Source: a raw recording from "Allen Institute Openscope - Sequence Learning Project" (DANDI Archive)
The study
Head-fixed mice on a running wheel passively watch three 2 s greyscale natural movie clips (A, B, C) while two-photon microscopy images four visual cortical areas at two depths each. Random-order sessions come before and after training sessions, in which A-B-C repeats for 50 min, then 20 min of random order. The study asks whether cortical neurons come to predict a learned sequence, and whether this is common to several areas.

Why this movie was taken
It is one of many recordings, not chosen for its content, from a training session (repeats 270-280 of 500; one earlier training session on record). Awake male mouse 695164 (142 days, Cux2-CreERT2;Camk2a-tTA;Ai93), area PM, 163 µm deep. GCaMP6f in upper-layer excitatory neurons brightens when a cell fires. Left: fluorescence. Right: same field as dF/F against each pixel's clip median, 0 to +19%. The clip lasts 59.32 s, 142 frames about 0.42 s apart, 1.21 µm per pixel. It opens during C; A starts at 0.8 s and every 6 s after, B at 2.8 s, C at 4.8 s. Running speed is 0 throughout. Four raw frames are averaged per frame, with smoothing; motion-corrected by the authors, bleaching uncorrected. Flickering speckle is noise; steady activity is hidden on the right.

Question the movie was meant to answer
Which cells, if any, change brightness, when, and is there any relation to the clips?

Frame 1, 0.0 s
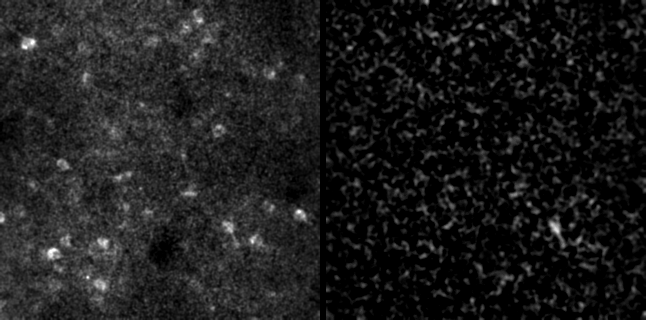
These are upper-layer excitatory neurons in PM, a higher visual area that receives input from primary visual cortex. Each spike opens voltage-gated calcium channels, and the calcium that enters binds GCaMP6f, which brightens within tens to hundreds of milliseconds and fades over several hundred more. At 0.42 s per frame, the movie therefore shows bursts of firing rather than single spikes. About twenty cell bodies stand out, several as rings because the indicator is largely kept out of the nucleus. They sit in a dim haze that is probably neuropil, the unresolved dendrites and axons, and the dark gaps are probably blood vessels. Brightness at rest also reflects expression level, so a bright cell is not necessarily an active one.

The experiment asks whether firing follows the clips, or comes to anticipate them after hundreds of A-B-C repeats. The mouse is stationary, so running is not driving the activity here.

Late in clip C, the population is mostly near its own baseline. The clear exception is one neuron in the lower right part of the field, whose soma and a short attached process, probably a dendrite, both rise above their median, suggesting recent firing. One frame cannot tell a response to C from spontaneous activity; recurrence at later C clips would help.

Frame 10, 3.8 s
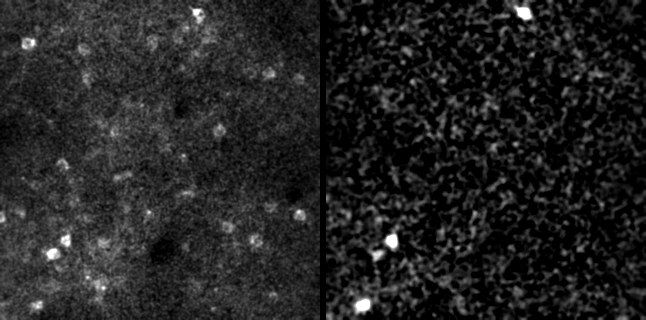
One lower-left neuron starts firing as clip B begins, and three others follow about a second into the clip, after near-quiet through clip A. The bright lower-left cell is already raised at 2.9 s, 0.1 s into B, and flares at 3.4 s. By 3.8 s it has fallen to about half, while its close neighbour, a cell near the lower-left corner and one at the top edge have all lit up. The corner cell was barely visible at rest, so its dim baseline said little about its ability to fire.

At 0.42 s per frame, the first cell's rise at the switch could be a fast response to B or firing that began late in A. The staggered timing could mean that each neuron prefers a different moment of B, but one presentation cannot exclude spontaneous firing, and adjacency does not show connection.

The lower-right neuron from the first note was at baseline by 0.4 s, then rose at 1.7 s with hazy patches that are probably neuropil, again at 2.1 s, still in A, and at 2.9 s in B. This argues against a C-specific response. Two central somata also rise at 2.9 s, but they lie in a band of scan lines brightened across the whole field, so they are uncertain.

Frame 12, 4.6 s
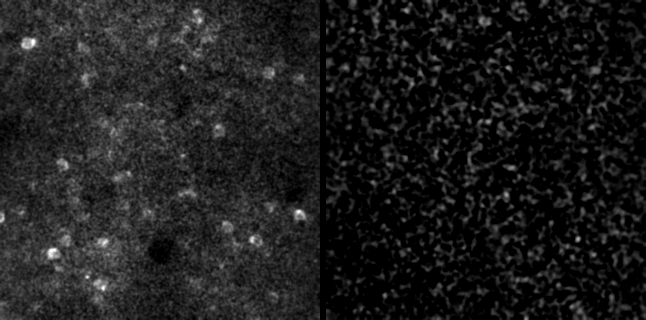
The four neurons stop firing strongly and the population returns to near baseline before clip B ends, so this episode lies within B. They do not switch off together. The corner cell drops from strong signal to near baseline by 4.2 s, while the top-edge cell is fading and the close neighbour of the first cell is still bright; all are quiet by 4.6 s. GCaMP6f's decay is similar enough between cells that these differences probably reflect when each burst ended and how large it was.

The first cell does not simply decay: it is slightly stronger at 4.2 s than at 3.8 s, so a few further spikes probably followed its initial burst, though the difference is close to its noise.

No soma clearly rises in the last 0.2 s before C, so this cycle shows no visible anticipation here. Whether the same cells fire at the next B, from 8.8 s, is the useful test.

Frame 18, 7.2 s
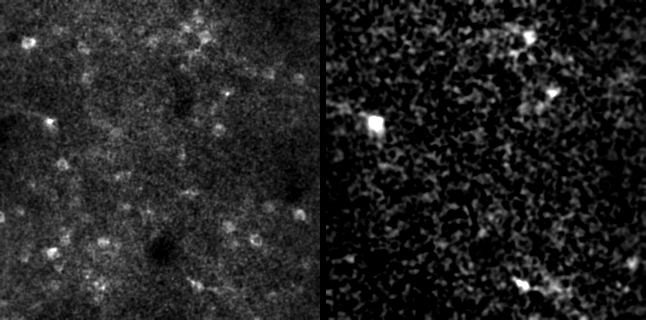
Different neurons fire in turn through clip C, so activity passes from one small group to another rather than the population firing together. A central-right cell is already strong at 5.0 s, about 0.2 s into C, along with a thin process, probably a dendrite carrying calcium from the same burst. As it decays, an upper-right cell flares at 5.5 s, two cells nearer the top at 5.9 s, and one near the right edge from 6.3 to 6.7 s. A lower-left burst at 6.3 s sits slightly beside the first B cell, so it may belong to an abutting neighbour.

By 7.2 s, 0.4 s into A, that group is quiet and others rise, strongest in a left-side cell hardly visible at rest. Steady cells stay in place, so focus shift alone is unlikely to explain it. This could reflect tuning to different clip moments, but the previous A was nearly quiet, so spontaneous firing remains possible.

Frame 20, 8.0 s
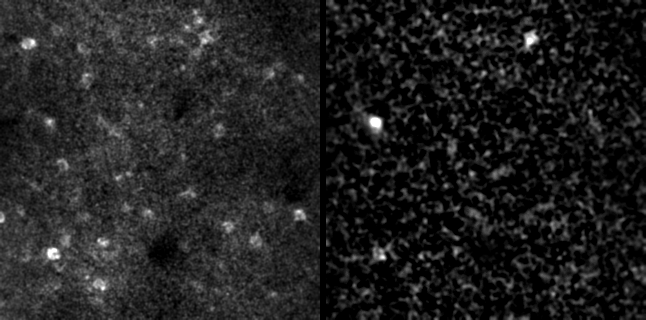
One neuron near the top of the field fires a strong burst about 0.8 s into A. It was already weakly active at 7.2 s; at 7.6 s its soma exceeds the display range and several dendrites light up around it, then by 8.0 s only a weaker somatic signal remains. Calcium in the dendrites suggests that spikes spread back from the soma and opened voltage-gated channels along them, though local synaptic input could contribute. The rapid loss implies that firing largely stopped soon after.

The left-side cell fades at 7.6 s but brightens again by 8.0 s, so it probably fired a second burst. A lower-right cell stays active through 7.6 s and is quiet by 8.0 s.

The previous A was nearly quiet, so these bursts are not a reliable response to A. The first B cell's soma may be rising weakly at 8.0 s, 0.8 s before B, but this is too faint to call anticipation.

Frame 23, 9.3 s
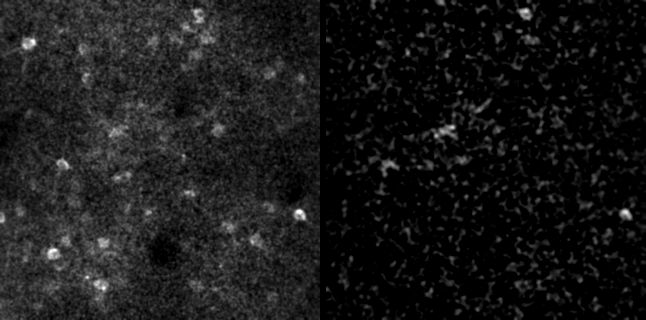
The bursts from clip A die away, and the population is near baseline as B begins. The left-side cell goes from a saturated signal at 8.0 s to a trace at 8.4 s, while the top neuron fades over about two frames. Both therefore probably stopped firing, with GCaMP6f's decay setting the tail. The first B cell's weak rise is gone by 8.4 s instead of building toward B, which further weakens the case for anticipation.

At 9.3 s, about 0.5 s into B, a few neurons rise modestly together: one at the top edge, one near the right edge, a left-side soma and a central soma. A thin process in line with the central soma is probably a dendrite, which would fit real calcium entry. But the rises are small, and several are in cells already bright at rest that also look sharper, so slight tissue movement could contribute.

The first B cell was already rising 0.1 s into the previous B and flared at 0.6 s, but it is quiet at both moments here, so that early response does not repeat. The other three lit up about 1 s into B, a moment still to come.

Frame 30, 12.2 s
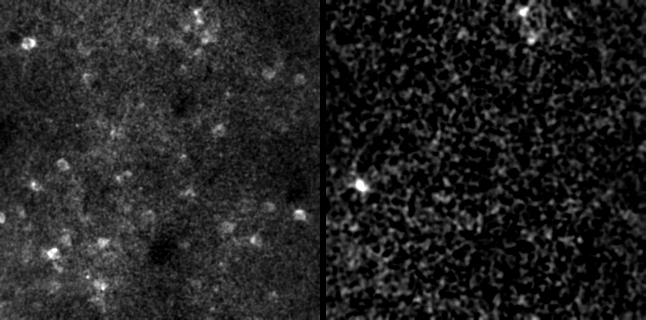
The lower-left neurons that fired 0.1 to 1.4 s into the first B stay quiet through this one, so their earlier bursts were not a reliable response to B. Spontaneous firing, or a response that varies between repeats, is now more likely. The top-edge cell, which fired about 1 s into the first B, does rise again here, and it and the right-edge cell stay raised to 9.7 s, when an upper-left cell joins weakly. All are gone by 10.1 s, which fits brief firing.

An upper-right neuron flares at 10.9 s and is quiet by 11.4 s. It lies about 15 µm from the cell that fired at 5.5 s. Its flare comes only about 0.1 s into C, so the spikes may have begun late in B.

By 12.2 s, 1.4 s into C, a left-side neuron hardly visible at rest bursts beyond the display range, having been quiet at 11.8 s. In the top cluster, the cell that rises at 11.8 s, 1.0 s into C, is one of the pair seen 1.1 s into the previous C, a hint of recurrence. The two that follow at 12.2 s are different: the top-edge cell and the neuron that burst in A at 7.6 s. The faint field-wide rise could be neuropil or a brightness fluctuation.

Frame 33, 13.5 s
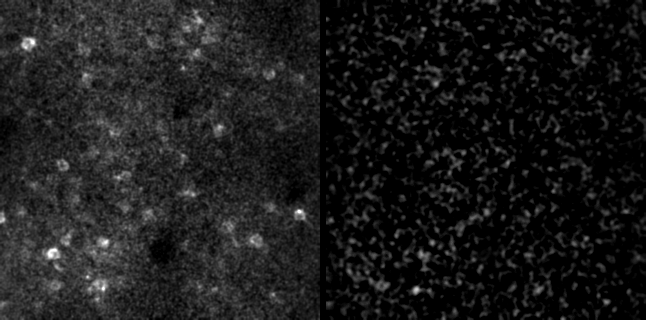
Firing ends abruptly in the late-C group and passes briefly to another lower-left neuron around the switch to A. The left-side cell and the two somata near the top are all near baseline by 12.6 s, before C ends, so their bursts were probably short and GCaMP6f cleared quickly.

At 13.0 s, 0.2 s into A, a lower-left soma that is dim at rest exceeds the display range, and a cell just below the top cluster rises weakly. The first is nearly back to baseline by 13.5 s. Neighbouring cells hold their positions, so real firing is more likely than tissue movement. The onset falls between 12.6 and 13.0 s, so at this frame rate late C, expectation of A and a fast response to A cannot be separated. Recurrence at 18.8 s would help.

The faint field-wide rise subsides too, lingering longest at lower left, perhaps as neuropil activity. By 13.5 s no whole soma is clearly active, only a small lower-left spot that is probably part of a cell or a neurite.

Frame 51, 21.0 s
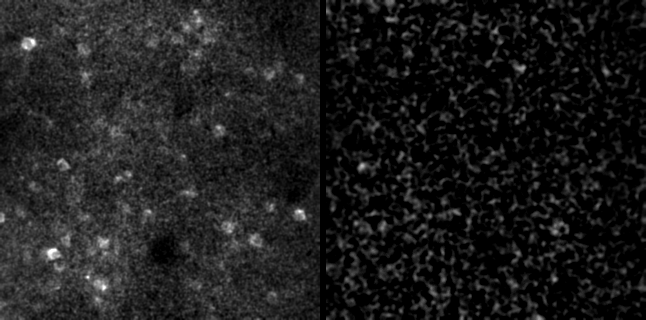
Sparse firing continues, with one or a few neurons active at different points in the sequence while most of the population stays near baseline. The lower-right neuron from the start of the movie fires strongly at 15.1 s, 0.3 s into B, close to where it rose in the first B, though it was quiet in the second. One cell in the top cluster is active at 16.0 s, 1.2 s into B, and the right-edge cell at 16.8 s, right at the switch to C. A right-side cell, dim at rest, exceeds the display range at 18.5 s, late in C; it lies about 80 µm from the cell active late in the earlier C at 6.3 to 6.7 s, so it is a different neuron.

The lower-left cell that fired at the last C-to-A switch fires again at 18.1 s, but this time inside C, and is quiet at 18.9 s, so its activity was not tied to the switch. The left-side cell that burst in C at 12.2 s now fires in A at 19.4 s.

The first B cell stays raised from 19.8 to 20.6 s, 1.0 to 1.8 s into A, with two central cells active at 20.2 s. It was quiet throughout the last B, so a strict preference for B looks unlikely. Spontaneous firing or variable responsiveness fits better. By 21.0 s only faint somatic rises remain.

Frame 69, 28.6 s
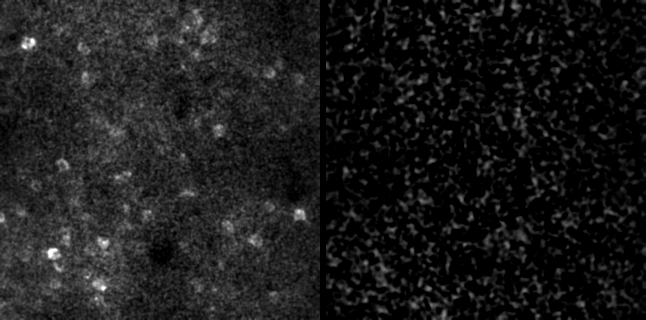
Firing passes between small groups of neurons for about five seconds, then nearly stops until late in B. A top-cluster cell bursts at 21.5 s, 0.7 s into B; the first B cell and the top neuron that burst in A at 7.6 s are active at 22.3 s, 1.5 s into B. The central-right cell last strongly active at 5.0 s then stays raised for about three seconds. It is up by 22.7 s, before C starts, peaks at 23.6 s and lasts past the switch to A, so it probably fired repeatedly and was not tied to one moment of C.

The top-edge neuron fires at 23.6 s, then another top-cluster cell gives one of the strongest bursts so far at 24.0 to 24.4 s. The first B cell is active from 24.0 to 24.8 s, so this burst began late in C rather than at the switch to A. Having fired in A, in B and in C, it is not selective for one clip. From 26.1 to 26.5 s its close neighbour, a central cell and the same top-cluster cell are active.

B then opens almost silent, but at 28.2 s, 1.4 s into the clip, the first B cell bursts again together with the right-edge cell, and both are quiet by 28.6 s. The first B cell was also active near this point in B at 4.2 and 22.3 s, which hints at a late-B preference.

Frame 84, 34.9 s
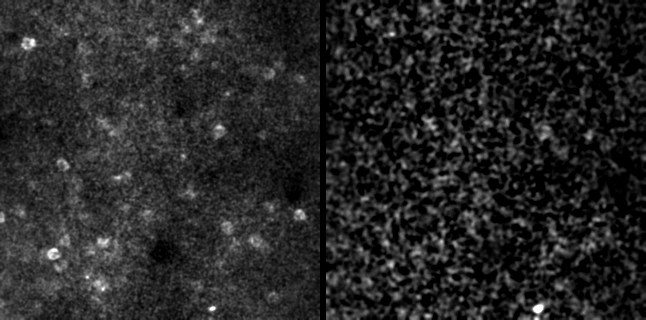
Single sites fire in turn with quiet stretches between them, and several cells suggested as recurrent do not repeat. At 29.4 s, 0.6 s into C, the top-edge and central-right neurons that burst at 23.6 s are near baseline, and the first B cell is quiet at the C-to-A switch near 30.8 s. Haze gathers at lower left there, probably neuropil activity, with one small lower-left site firing just before, at 30.3 s.

B brings more. At 33.2 s, 0.4 s into the clip, a lower-right neuron fires one of the strongest bursts of this stretch. A left-side neuron, dim at rest, follows at 33.7 s. At 34.1 s, 1.3 s into B, the first B cell rises modestly again, the fourth B in which it has done so 1.3 to 1.5 s after onset. It skipped two others and has fired in A and C, so the tendency is not exclusive.

A compact structure at the bottom edge, nearly hidden at rest, bursts at 29.0 s, 0.2 s into C, rises again at 33.2 s, and at 34.9 s, 0.1 s into the next C, outshines every soma. It could be a cell caught near its edge, or a thick dendrite. Two successive C onsets hint at a link with C, but the rise in B weakens it. The whole field brightens faintly at 34.9 s, probably from neuropil, since the resting somata show no dimming that would point to axial movement.

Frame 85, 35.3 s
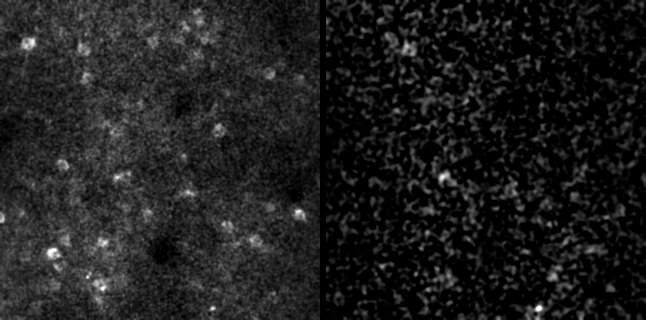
The bottom-edge structure loses about half its calcium signal within one frame, while two other sites become active about 0.5 s into C. It stays the same compact size as it fades, as expected if a brief burst ended and GCaMP6f is decaying. Its identity as a soma edge or thick dendrite is still open.

A left-of-centre neuron, already visible at rest, now rises clearly, probably from a short burst begun after C started. An upper-left soma rises more modestly; it was also weakly active in B at 9.7 s. The field-wide rise fades at the same time. The other resting somata keep their brightness and position, so both rises probably report real firing rather than a focus shift, and the fading haze is probably reduced neuropil activity.

The upper-right neuron that flared at the matching moment of C at 5.5 s is quiet, so that response does not repeat here.

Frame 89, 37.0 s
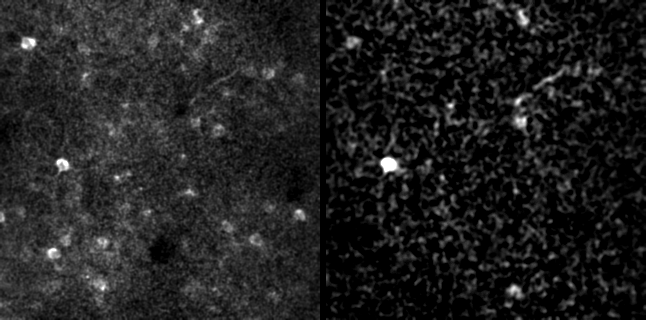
The population falls almost silent through the rest of C, then several neurons become active together around the switch to A. The left-of-centre neuron and bottom-edge structure are at baseline by 35.8 s, and the upper-left soma follows by 36.2 s. At 36.6 s, 0.2 s before A, there is at most a faint upper-right rise.

By 37.0 s, 0.2 s into A, a left-side neuron visible at rest exceeds the display range, which fits a strong burst. A top-cluster neuron, a soma near the bottom and the central-right cell rise less. The long thin neurite beside the central-right cell follows the same curved path as the process that lit up with this cell at 5.0 s, so it is probably its dendrite, carrying calcium from the same firing. The cell was active near the start of C at 5.0 s and now fires near the start of A, so it is not tied to one clip.

The lower-left cell active around this switch at 13.0 s is quiet, which argues against a reliable response by it. Onset between 36.6 and 37.0 s cannot separate anticipation from a fast response.

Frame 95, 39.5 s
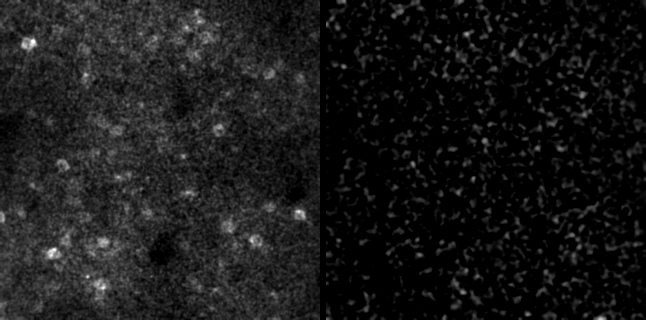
The activity around the switch to A ends quickly, and the population is nearly silent through late A and into B. By 37.4 s the left-side neuron has gone from saturation to baseline, and the top-cluster neuron and bottom soma are quiet too, which fits brief bursts followed by GCaMP6f's decay. Most strong bursts in this movie lose a similar share of their signal in one frame.

The central-right soma instead grows stronger as its neurite goes dark, then fades by 37.9 s. The same order, process first to vanish and soma last, was seen at 5.0 to 5.5 s. A thin dendrite probably clears calcium faster because it has more membrane for its volume, while a few more spikes kept the soma raised. Also at 37.4 s, 0.6 s into A, the lower-left corner cell that fired in the first B fires again, so it is not B-specific.

The top neuron that fired 0.8 s into an earlier A stays quiet here. No soma clearly rises just before B, and the lower-left B group is silent 0.7 s into it. A small bottom-edge signal at 39.5 s is too close to the border to interpret.

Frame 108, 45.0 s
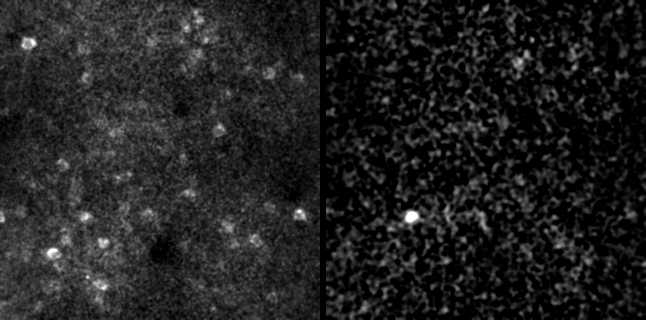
The lower-left neuron first seen in B fires strongly again late in B, exceeding the display range at 40.4 s, 1.6 s into the clip, and is back near baseline by 40.8 s, as C starts. It was also active 1.3 to 1.5 s into B at 4.2, 22.3, 28.2 and 34.1 s, so five of seven Bs now show activity near this point. Still, it skipped two and fired in A and late in C, so irregular firing remains plausible.

Somata then stay mostly quiet through C and A, apart from an upper cell that rises at 42.9 s, 0.1 s into A. A diffuse lower-left rise from 42.1 to 43.8 s, strongest around the switch to A, probably reflects neuropil activity. Similar haze appeared near the C-to-A switches at 13 and 30.7 s, a tentative hint of recurring input, but it also rose during B around 27 to 28 s.

At 45.0 s, 0.2 s into B, the dim left-side neuron that fired 0.9 s into B at 33.7 s bursts again, with a weaker rise in the top cluster and a thin neurite of uncertain origin. Both of its bursts fall in B, but it was silent in the B between them. With onset after 44.6 s, late-A firing, anticipation and a fast B response cannot be separated.

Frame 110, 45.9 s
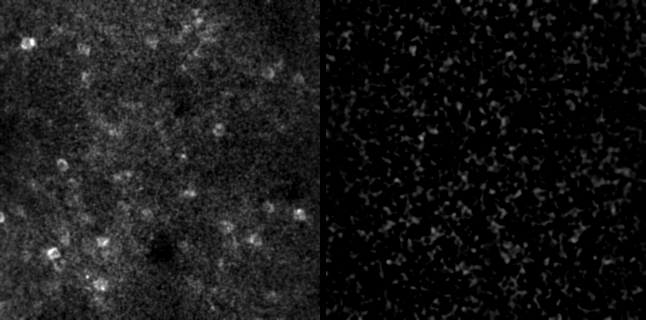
The left-side neuron's burst ends within one frame, and the population falls quiet through the first half of B. The soma exceeded the display range at 45.0 s but is at baseline by 45.4 s, 0.6 s into B, and has almost vanished from the fluorescence. A few spikes clustered near the switch, followed by GCaMP6f's decay, probably explain this. With no renewed rise by 45.9 s, there is no sign of sustained firing as B plays.

The weak top-cluster rise and the thin neurite disappear at the same time, and the field-wide signal drops by about 1%. The resting somata are unchanged, so a fall in neuropil activity is a better guess than axial movement.

The lower-left group is silent 0.6 and 1.1 s into B, again arguing against a reliable early-B response. The first B cell's possible late-B preference remains untested here, since its matching moment, 1.4 to 1.6 s into B, comes just after 45.9 s.

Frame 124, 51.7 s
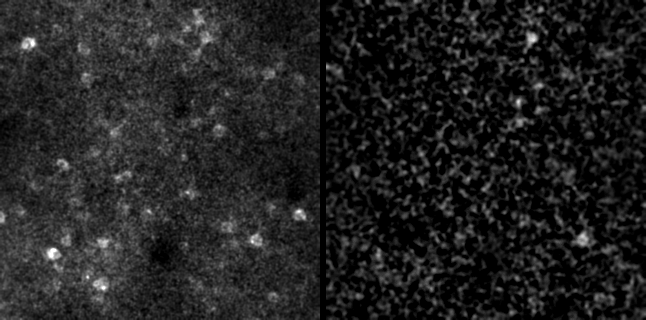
The population stays sparse, with one strong event late in C and weaker ones in A and B. The first B cell is quiet at 46.3 s, 1.5 s into the clip, and still at 46.7 s, so it skips this B and its late-B tendency is weakened.

By 48.0 s, 1.2 s into C, the left-of-centre soma that rose early in C at 35.3 s exceeds the display range, and it is quiet one frame later, which fits a brief burst. Both of its events fall in C, but at different moments of it. At 48.8 s, right at the switch to A, the upper cell that rose at the previous C-to-A switch, at 42.9 s, rises again. Two successive switches are a hint of a relation to the A onset, though it was quiet at most earlier ones. No strong activity follows from 49.6 to 50.9 s.

At 51.7 s, 0.9 s into B, a top-cluster neuron and a lower-right neuron rise modestly. This top neuron is the one active in B at 22.3 s, but it fired most strongly in A, at 7.6 s; the cluster cell active at 16.0 s is another neuron. The field rises too, so neuropil could contribute. The lower-left B group shows no clear burst.

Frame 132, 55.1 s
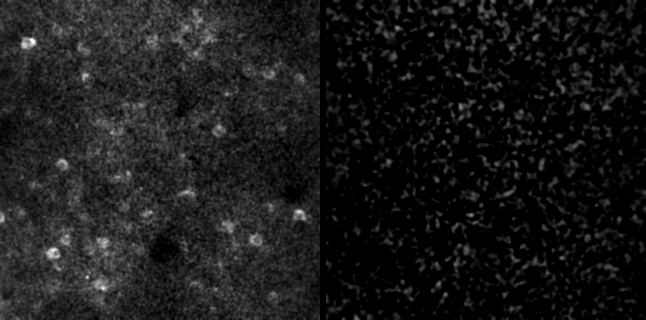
The first B cell fires again 1.4 s into B (52.2 s), near the same clip time as at 4.2, 22.3, 28.2, 34.1 and 40.4 s, so its late-B tendency gains support. It is still not reliable or exclusive: it was quiet near this moment in three other Bs and has fired in A and C. The top-cluster and lower-right rises have faded by then.

The central-right cell then gives the strongest burst of this stretch at 52.6 s, about 0.2 s before C, with the near part of its dendrite lit, and decays into C. It was also active around the B-to-C switch at 5.0 and 22.7 s. This could be anticipation or a response to the end of B, but it was quiet at most other switches, and a frame averages enough time to reach the switch itself.

Activity passes through different cells in C. A soma near the bottom exceeds the display range at 53.0 s and is fading by 53.4 s; several other somata look weaker at 53.0 s, so slight movement may contribute. A lower-left neuron rises at 53.4 s and shows its cytoplasmic ring at 53.8 s, with a left-side soma, dim at rest, and an upper-right cell. Another left-side soma follows at 54.3 s. All are quiet by 54.7 s, just before A, and remain so 0.3 s into it, so this switch shows no visible anticipation. The haze drops too, most at lower left, probably from reduced neuropil activity.

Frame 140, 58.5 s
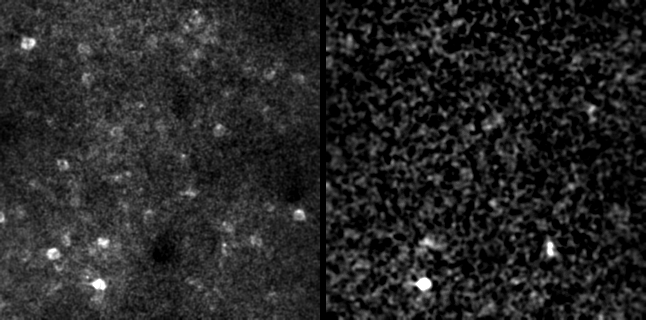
The population stays almost silent through the rest of clip A and the first half of B, then a few sites become active late in B. No soma clearly rises at 56.4 or 56.8 s, so this A-to-B switch shows no visible anticipation.

At 58.1 s, 1.3 s into B, one lower-left soma rises modestly with surrounding haze, probably neuropil, and the bottom-edge structure rises weakly. By 58.5 s a soma below the first exceeds the display range, so it probably fired a strong burst within the last 0.4 s, while the first stays weakly raised. Both lie about 60 µm from the first B cell, which shows no clear burst here, so they are different neurons and do not extend its late-B tendency. Neither fired clearly at this moment in earlier Bs.

A narrow, elongated site at lower right also lights up, next to a soma that does not brighten. The same site lit up in A at 7.6 s, so it is probably a dendrite or a grazed soma edge that carries its own calcium signals. The whole field rises slightly, but the resting somata change no more than their noise, so axial movement need not be invoked.

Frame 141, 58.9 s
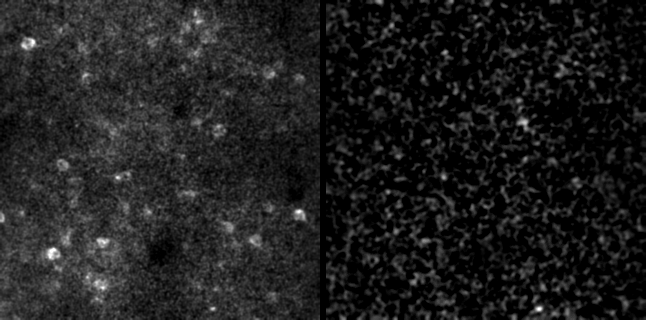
The late-B activity ends together as the sequence switches to C. By 58.9 s, 0.1 s into C, the lower-left soma has gone from beyond the display range to near baseline, its neighbour's weak rise has faded, and the narrow lower-right site is quiet. A brief burst followed by GCaMP6f decay explains the soma, since other strong bursts here also lost most of their signal in one frame. The field-wide rise subsides too, probably with the neuropil.

Two small rises remain. One is the central-right cell, which was also active near the B-to-C switch at 5.0, 22.7 and 52.6 s; the other is the bottom-edge structure, which also rose just after C began at 29.0, 34.9 and 40.8 s. Both have stayed silent at other C onsets and fired elsewhere in the sequence, so these are hints of a link to the start of C, not responses.

Across the minute, firing is sparse and varies between repeats. The first B cell's late-B tendency, in six of ten Bs, is the best hint of a clip relation, with no convincing anticipation.

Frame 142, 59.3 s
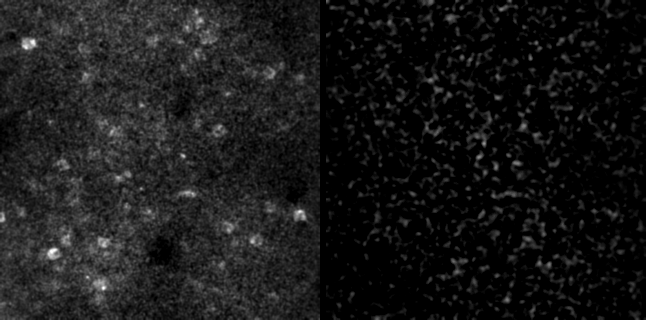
The population falls back to baseline half a second into C, and no neuron fires clearly. The small rises in the central-right cell and the bottom-edge structure fade within one frame, so they were probably a few spikes at most. The upper-right neuron active at this point in C at 5.5 s, the left-of-centre one at 35.3 s and the lower-left one that was rising at 53.4 s all stay quiet, so none shows a reliable early-C response. A faint linear rise along the elongated structure near the centre, perhaps a dendrite or grazed soma, barely exceeds the noise.

The surrounding haze also dims, most at lower left, where neuropil signal rose late in B. Reduced input there is the likelier cause, because the field as a whole has hardly bleached over the minute. With about ten presentations of each clip, this minute can suggest a late-B tendency in one neuron but cannot establish tuning or sequence learning.

